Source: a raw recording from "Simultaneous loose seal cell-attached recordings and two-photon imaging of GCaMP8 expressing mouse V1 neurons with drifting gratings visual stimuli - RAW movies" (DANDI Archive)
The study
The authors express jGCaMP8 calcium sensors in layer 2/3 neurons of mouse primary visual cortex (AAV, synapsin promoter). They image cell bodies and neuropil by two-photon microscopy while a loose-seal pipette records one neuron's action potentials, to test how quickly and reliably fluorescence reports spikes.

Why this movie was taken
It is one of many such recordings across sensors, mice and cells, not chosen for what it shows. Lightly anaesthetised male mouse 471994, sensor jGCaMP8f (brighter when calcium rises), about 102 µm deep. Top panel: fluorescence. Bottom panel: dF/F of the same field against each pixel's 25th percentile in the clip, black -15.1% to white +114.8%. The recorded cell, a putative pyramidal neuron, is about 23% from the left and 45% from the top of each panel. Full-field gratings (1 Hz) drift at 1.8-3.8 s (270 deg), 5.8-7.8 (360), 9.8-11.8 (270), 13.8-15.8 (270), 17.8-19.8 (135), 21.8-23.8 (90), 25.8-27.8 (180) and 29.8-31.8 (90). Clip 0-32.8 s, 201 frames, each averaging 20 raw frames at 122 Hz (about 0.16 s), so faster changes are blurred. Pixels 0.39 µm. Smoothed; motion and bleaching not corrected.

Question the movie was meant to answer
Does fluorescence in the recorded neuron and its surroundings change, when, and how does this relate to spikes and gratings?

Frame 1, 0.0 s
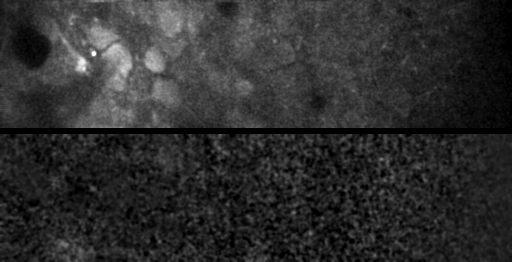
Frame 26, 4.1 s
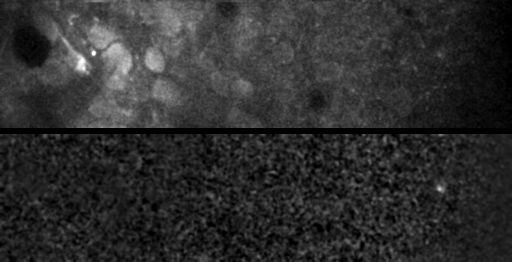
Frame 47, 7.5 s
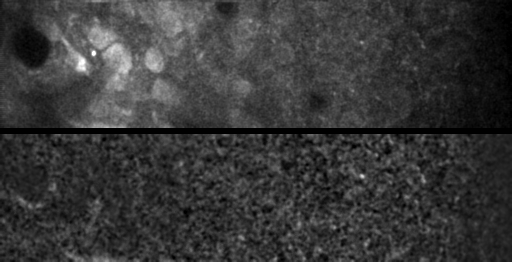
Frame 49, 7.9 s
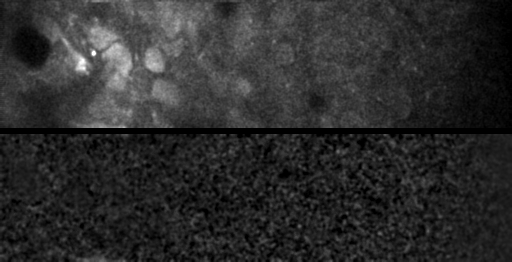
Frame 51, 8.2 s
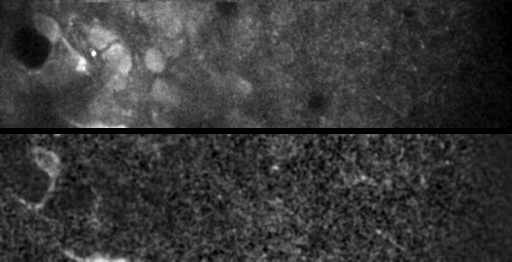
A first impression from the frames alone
A process is silent during every grating, whatever the direction, and is released in blanks. Seen: the spot is lit in blanks (about 1.8, 4.1-4.6, 5.6, 9.3, 12.1, 16.1, 20.3, 24.3, 28.0-29.8, 32.1 s). It goes dark within roughly 0.45 s of all eight grating onsets, covering five directions, and usually relights 0.2-0.5 s after offset. The burst after the 180 deg grating saturates dF/F. Known: many VIP interneurons in awake mouse V1 are suppressed by high-contrast gratings (PMC7591255). Inference: this is a neurite of a stimulus-suppressed neuron, possibly with offset rebound. In a synapsin-driven field viewed for spiking cells, a suppressed element can be missed because it signals only in the blanks. A luminance-driven response to the blank screen is an alternative.

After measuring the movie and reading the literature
A bright dot flashes mainly between visual stimuli
In the visual cortex of a lightly anaesthetised mouse, one tiny bright spot went quiet within about half a second of all eight moving-stripe displays (five directions) and lit up again in the grey pauses.

What could not be tested comes first: the rest of this recording, lower contrasts, other blank luminances and the dot's cell type. What follows rests on one dot, eight gratings and five directions.

The dot, about 2 um across and far from the recorded neuron, is active in an inverted way. Of its 25 upward jumps in fluorescence, 23 fall in grey periods, two in the first 0.3 s of a grating, and none later in any of eight gratings. The alignment survives allowing for the choice of lag (p = 0.0002) and, narrowly, for 223 candidate points (0.045). Surrounding tissue does not follow, and drift is sub-pixel. Averaging 20 raw frames blurs timing and could hide small events: injected events of 20 units were missed 64% of the time, events of 40 never. It could not create alignment with the stimulus.

The first reading needs three repairs. The dot is not silent from onset: a fresh rise began about 0.2 s into grating 4. It is not visibly a process. Its twin at the frame edge is the same point scanned again as the mirror flew back.

The best reading is a small piece of one neuron that gratings silence. Activity returns 0.25-0.64 s after the stripes vanish in nine of nine grey periods, so an offset drive may contribute. The late-grating signal matches the quiet floor of the blanks, so suppression below baseline is not shown. Brightness is an unlikely cause because the blank was mean-luminance grey.

Another mouse offers electrical support. In rec_15986846 a putative pyramidal neuron fired 48 action potentials in 11 groups, all in blanks (interval shuffle p = 0.002, circular shift 0.03, uncorrected, noticed post hoc). Recorded neurons in four other movies fired in both conditions. Weaker blank-preferring spots exist in rec_15986817 and rec_15986844, and rec_15986827 has many affected by whole-field fluctuations, so the dot is neither unique nor shown to be common.

A VIP interneuron remains possible but unsupported. VIP cells are a major suppressed-by-contrast group in V1 (PMC7591255), yet are reported as driven by gratings under anaesthesia (PMC4460767).

I found no report of this in the passages of the source paper read; it scores cells whose fluorescence increases during stimuli. Suppressed-by-contrast neurons are long known, so this is a new case of a known kind. What is left as new is small: one unlabelled dot and one putative pyramidal cell under anaesthesia. That cell's full recording could test whether all eight directions silence it.

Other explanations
1. Offset-driven neuron with low baseline, rather than tonic suppression: about 20%, may coexist. For: first rises at 0.25-0.64 s in 9 of 9 blanks. Late-grating signal sits at the quiet-blank floor (19.6 vs 20.7 for the blanks' 10th percentile), so suppression BELOW baseline is not shown. Against: rises also occur 1.66-1.92 s into blanks, and running bursts end after onset. Not separable at 0.16 s per frame.
2. VIP or other interneuron as the cell type: about 30%, within explanation 1 or the main one. For: VIP cells are a major suppressed-by-contrast source in awake V1. Against: anaesthesia. Untested.
3. Long-range axon bouton: less likely, as virus was injected into V1. Untested.
4. Luminance response: about 4%. Blank at mean luminance; display calibration unchecked.
5. Chance alignment: about 3%, after allowing for 223 points (corrected p 0.045, limited by shuffle number).
6. Focus shift, movement, light leak: under 2%.
7. Two branches of one neurite: rejected, flyback duplicate.

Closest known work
Nearest: PMC7591255 (passages opened). High-contrast gratings of all directions suppress a substantial fraction of VIP neurons below blank; suppressed-by-contrast neurons are put at 1-5% in older work; such suppression was rare in other cell lines. Same: suppression across directions, 2 s gratings, grey blank. Differs: labelled cells and locomotion recorded. Left as new: one unlabelled dot, plus one electrically recorded putative pyramidal cell, under light anaesthesia.
PMC4460767 (passages opened): urethane-anaesthetised V1; VIP cells driven by gratings; no suppression in passages read.
PMC8655498 (passages opened): V1 units respond when a drifting grating suddenly stops. Differs: grating freezes, not replaced by grey.
PMC12369306 (passages opened): post-inhibitory rebound in anaesthetised V1, induced optogenetically.
PMC6098074 (passages opened): calretinin cells, 2 s gratings, isoluminant grey; no blank-only response in passages read.

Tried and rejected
Top-edge partner as second neurite: flyback duplicate. Seed-correlation map for an attached dendrite: nothing convincing beyond the halo. Field-wide suppression: no; in the main movie 8 points have AUC <= 0.30 (grating-preferring) and 2 have >= 0.70, the spot and its duplicate. Blank-only firing as a general property: no; action potentials in gratings are 4 of 7 here, 5 of 14 (rec_15986817), 9 of 15 (rec_15986857), 25 of 81 (rec_15986827); rec_15986844's cell did not fire. Clean absence elsewhere: not established; weak candidates remain in rec_15986844, rec_15986817 and rec_15986827. Strict silence from grating onset: rejected by the rise at 14.02 s.

